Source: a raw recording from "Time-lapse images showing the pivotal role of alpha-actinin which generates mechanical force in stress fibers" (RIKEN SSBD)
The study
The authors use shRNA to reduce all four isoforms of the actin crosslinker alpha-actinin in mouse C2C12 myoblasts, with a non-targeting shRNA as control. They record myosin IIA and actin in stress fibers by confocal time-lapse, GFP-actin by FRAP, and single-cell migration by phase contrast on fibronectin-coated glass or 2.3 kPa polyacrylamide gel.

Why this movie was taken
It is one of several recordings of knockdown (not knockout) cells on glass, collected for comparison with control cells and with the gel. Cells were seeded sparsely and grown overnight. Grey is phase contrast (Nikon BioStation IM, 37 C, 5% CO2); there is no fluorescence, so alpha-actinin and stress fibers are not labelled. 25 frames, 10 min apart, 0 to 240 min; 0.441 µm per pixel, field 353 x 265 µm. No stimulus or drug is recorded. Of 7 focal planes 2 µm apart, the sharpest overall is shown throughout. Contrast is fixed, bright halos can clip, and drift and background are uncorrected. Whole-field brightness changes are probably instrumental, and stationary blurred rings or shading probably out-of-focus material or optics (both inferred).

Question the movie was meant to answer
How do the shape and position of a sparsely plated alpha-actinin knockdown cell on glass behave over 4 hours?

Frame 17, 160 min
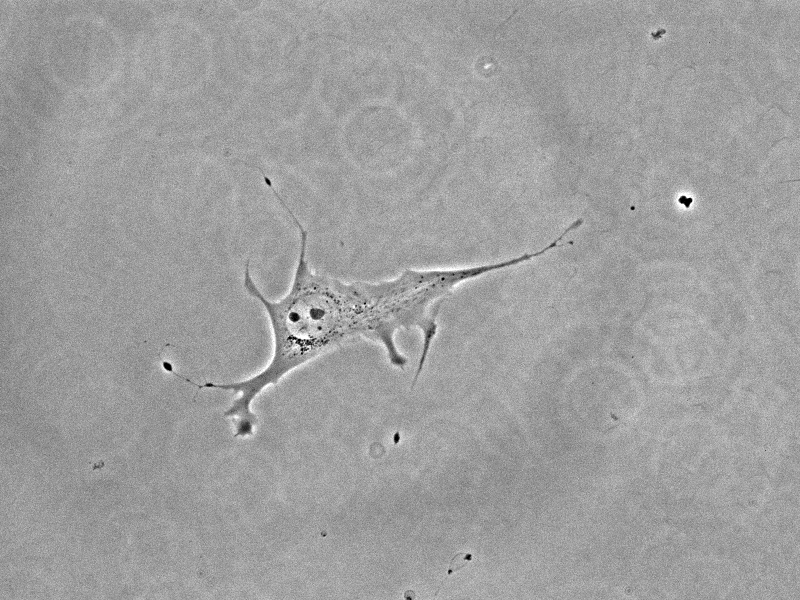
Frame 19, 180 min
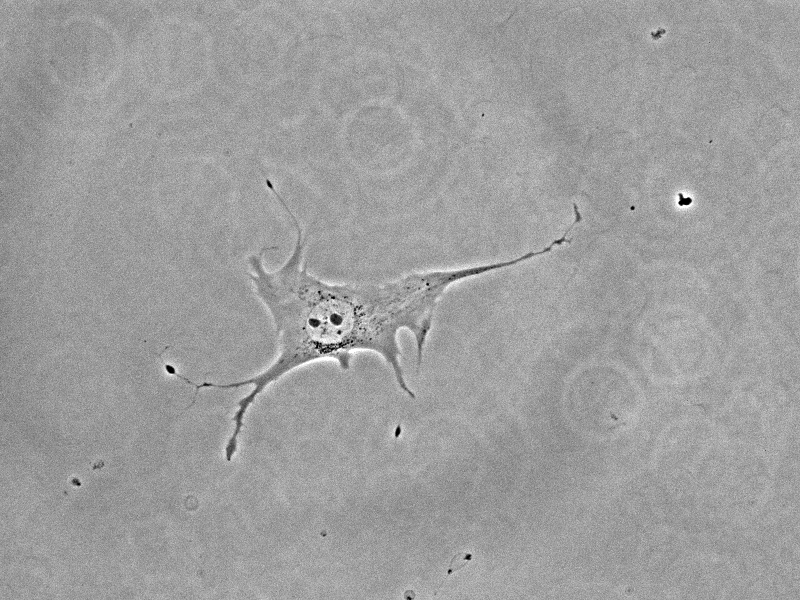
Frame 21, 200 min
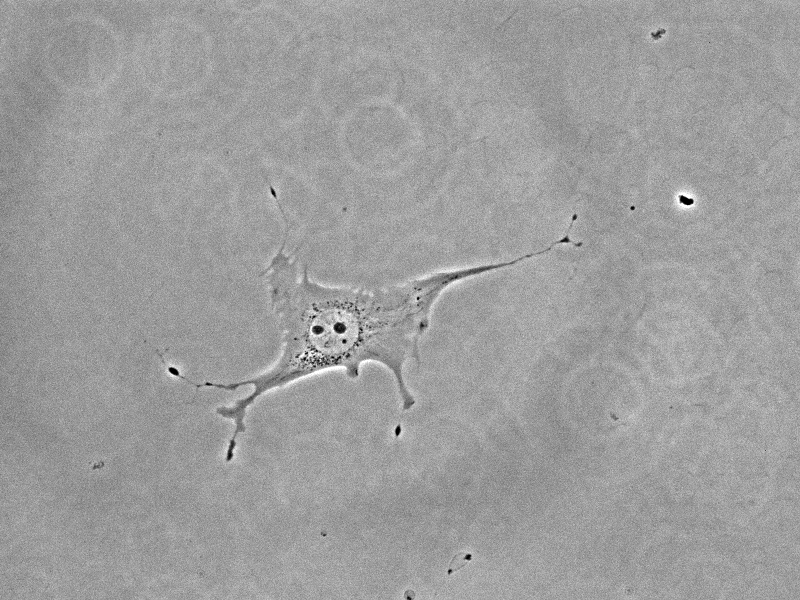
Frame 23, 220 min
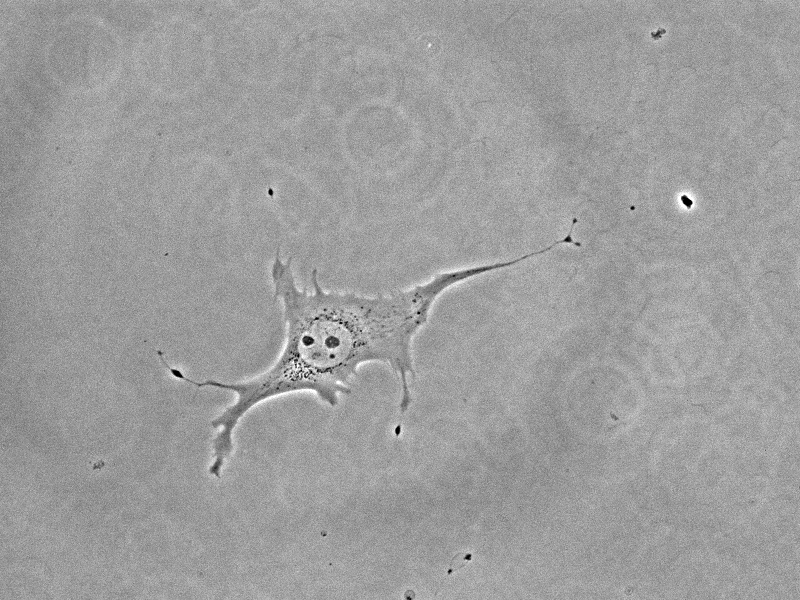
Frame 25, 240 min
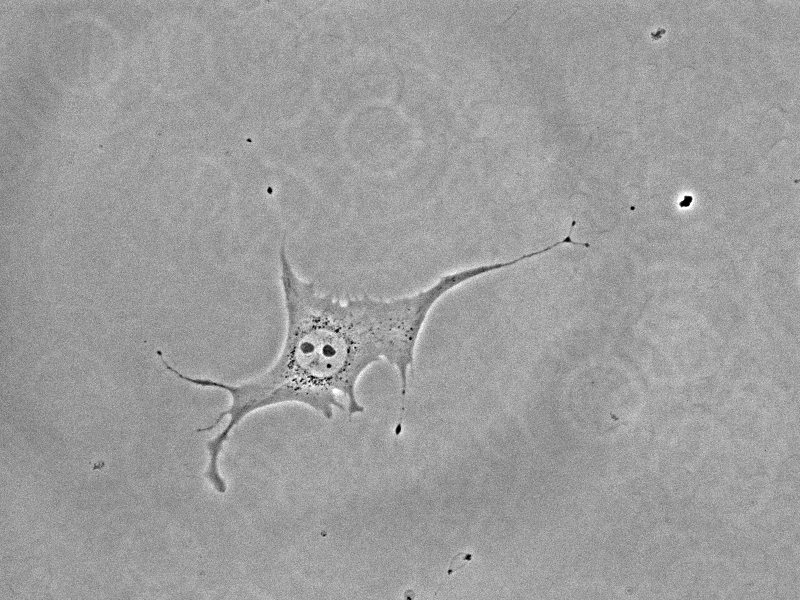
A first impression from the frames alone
A new process appears to take over an anchor bead left by a different, disappearing tail. Seen: a stub beside the old lower tail at 150 min becomes a process that grows toward the old tail's bead. The old shaft shrinks and sheet fills the notch between them by 190 min. By 230-240 min the new process has drained into a strand that ends at the same bead. The bead moves cellward fastest at about 140-190 min, when no link is visible and the old shaft is withdrawing, then nearly stalls. Inference: the cell may hand an existing attachment from one arm to another, either by new contact or by an unseen tether sliding or zippering sideways. That would let a rear anchor persist although the arm that made it is gone, a route to incomplete rear release that the usual picture of tail detachment does not include.

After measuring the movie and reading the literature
New cell arm takes over an old thread
In one crawling muscle-precursor cell, a new arm grew to meet the faint thread between a shrinking tail and its bead, and afterwards the thread seemed to lead to the new arm while the old tail vanished.

The test that would settle this, fast membrane imaging of the fibre, cannot be run: there is no label and frames are 10 min apart. The claim rests on one event in one cell.

The lower tail of this alpha-actinin knockdown myoblast ends in a dark bead, followed in 25 of 25 frames; it moves 7.9 um towards the cell while fixed debris stays put. From 150 min a stub grows beside the tail. Both shafts are visible together at 160-190 min, so the new one is not the old one displaced. The old shaft then disappears, and by 230-240 min the new arm has thinned to a beaded strand aimed at the same bead.

The first reader saw no link while the bead moved fastest. Averaging frames reveals a faint one: at 150-170 and 160-180 min (overlapping groups) a strand leaves the bead at 12-14 degrees, stronger than all 300 background sites, and the same window behind the bead is empty. The evidence has limits. Single frames are marginal, and 200 min fails outright (p=0.77). Scans from 190 min reach nearly to the arm's tip. Over all angles the far-side control is p=0.02. The angle cannot say which shaft the strand reaches at 170 min.

The new tip's distance from the line between old shaft and bead falls from 11.7 um at 150 min to 1.0 um at 180 and stays within 1 um. No old shaft-to-new arm strand was found afterwards, a weak negative without a matched positive. The simplest reading is one fibre met part-way by the new arm, with its root passing to that arm as the bases merged. Contact, fusion and load transfer are untested; a bead that hardly moves after 190 min does not show the new arm pulling.

Of five bead tethers approached by neighbouring protrusions, one is this handoff. Two were re-rooted by merging sheets, in the same cell and in a control. Two, both in another control movie, were not taken over at first contact; one bead was later covered or absorbed. These are examples by eye, and no knockdown effect can be claimed.

Each frame is one plane chosen from seven, so a focus change could hide or reveal a faint strand, and height is unknown. My averaging could not create the two shafts, the bead or the final strand, which are visible in single frames; the averaged link depends on it.

The nearest opened paper reports daughter cells respreading along retraction fibres. What is left is transfer between two arms of one interphase cell, absent from seven literature searches and the passages read. The source paper was not found.

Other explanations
1. Tether breaks and the new arm contacts the bead or its stump afresh. For: weak single-frame strand; bead movement stalls. Against: averaged strand at 150-180 min, and bead moves cellward fastest then. About 0.17.
2. New arm leaves its own fibre that only lies in line with the bead, no link. For: bead static after 190 min; no pull shown; neighbouring protrusions in control other6 touched or approached beads without takeover at first. Against: tip on the old line within about 1 um, strand aims at the bead. About 0.14.
3. New process is the old shaft displaced: excluded, both visible at 160-190 min.
4. Drift or a second bead: excluded by checks. Different height or focus: cannot be tested in the single plane supplied. About 0.04.

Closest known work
Nearest: PMC7614879 (opened): states that daughter cells respread along retraction fibres and reoccupy the mother's footprint. Same: a later protrusion uses an anchored fibre. Differs: after mitosis. Left as new: transfer of one tail fibre between two arms of an interphase cell.
PMC8257581 (opened in passages): cells attracted back to their own footprints; no fibre handoff in those passages.
PMC4167701 (abstract only): filopodial adhesions mature when a lamellipodium advances beside them; leading edge, not a tail.
PMC11473597, PMC9786993 (abstracts only): migrasomes on retraction fibres; a possible identity for the bead, untested.
PMC11347286 (opened in passages): crosslinker mechanics, no tail handoff.

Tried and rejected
End-to-end ridge test: rejected because endpoint jitter let lines include the shafts. Bead axis: 5-15 deg, too noisy to tell the arms apart. First bead tracking: cut off by its window. Old shaft to mid-line at 170 min: p=0.085. Stub to bead at 150 min: p=0.57, as expected if not yet linked. Other tethers: mostly respreading along the tail's own fibre. My earlier draft called other6 lower left a clean counter-case; its bead is in fact covered or absorbed at frame 20.

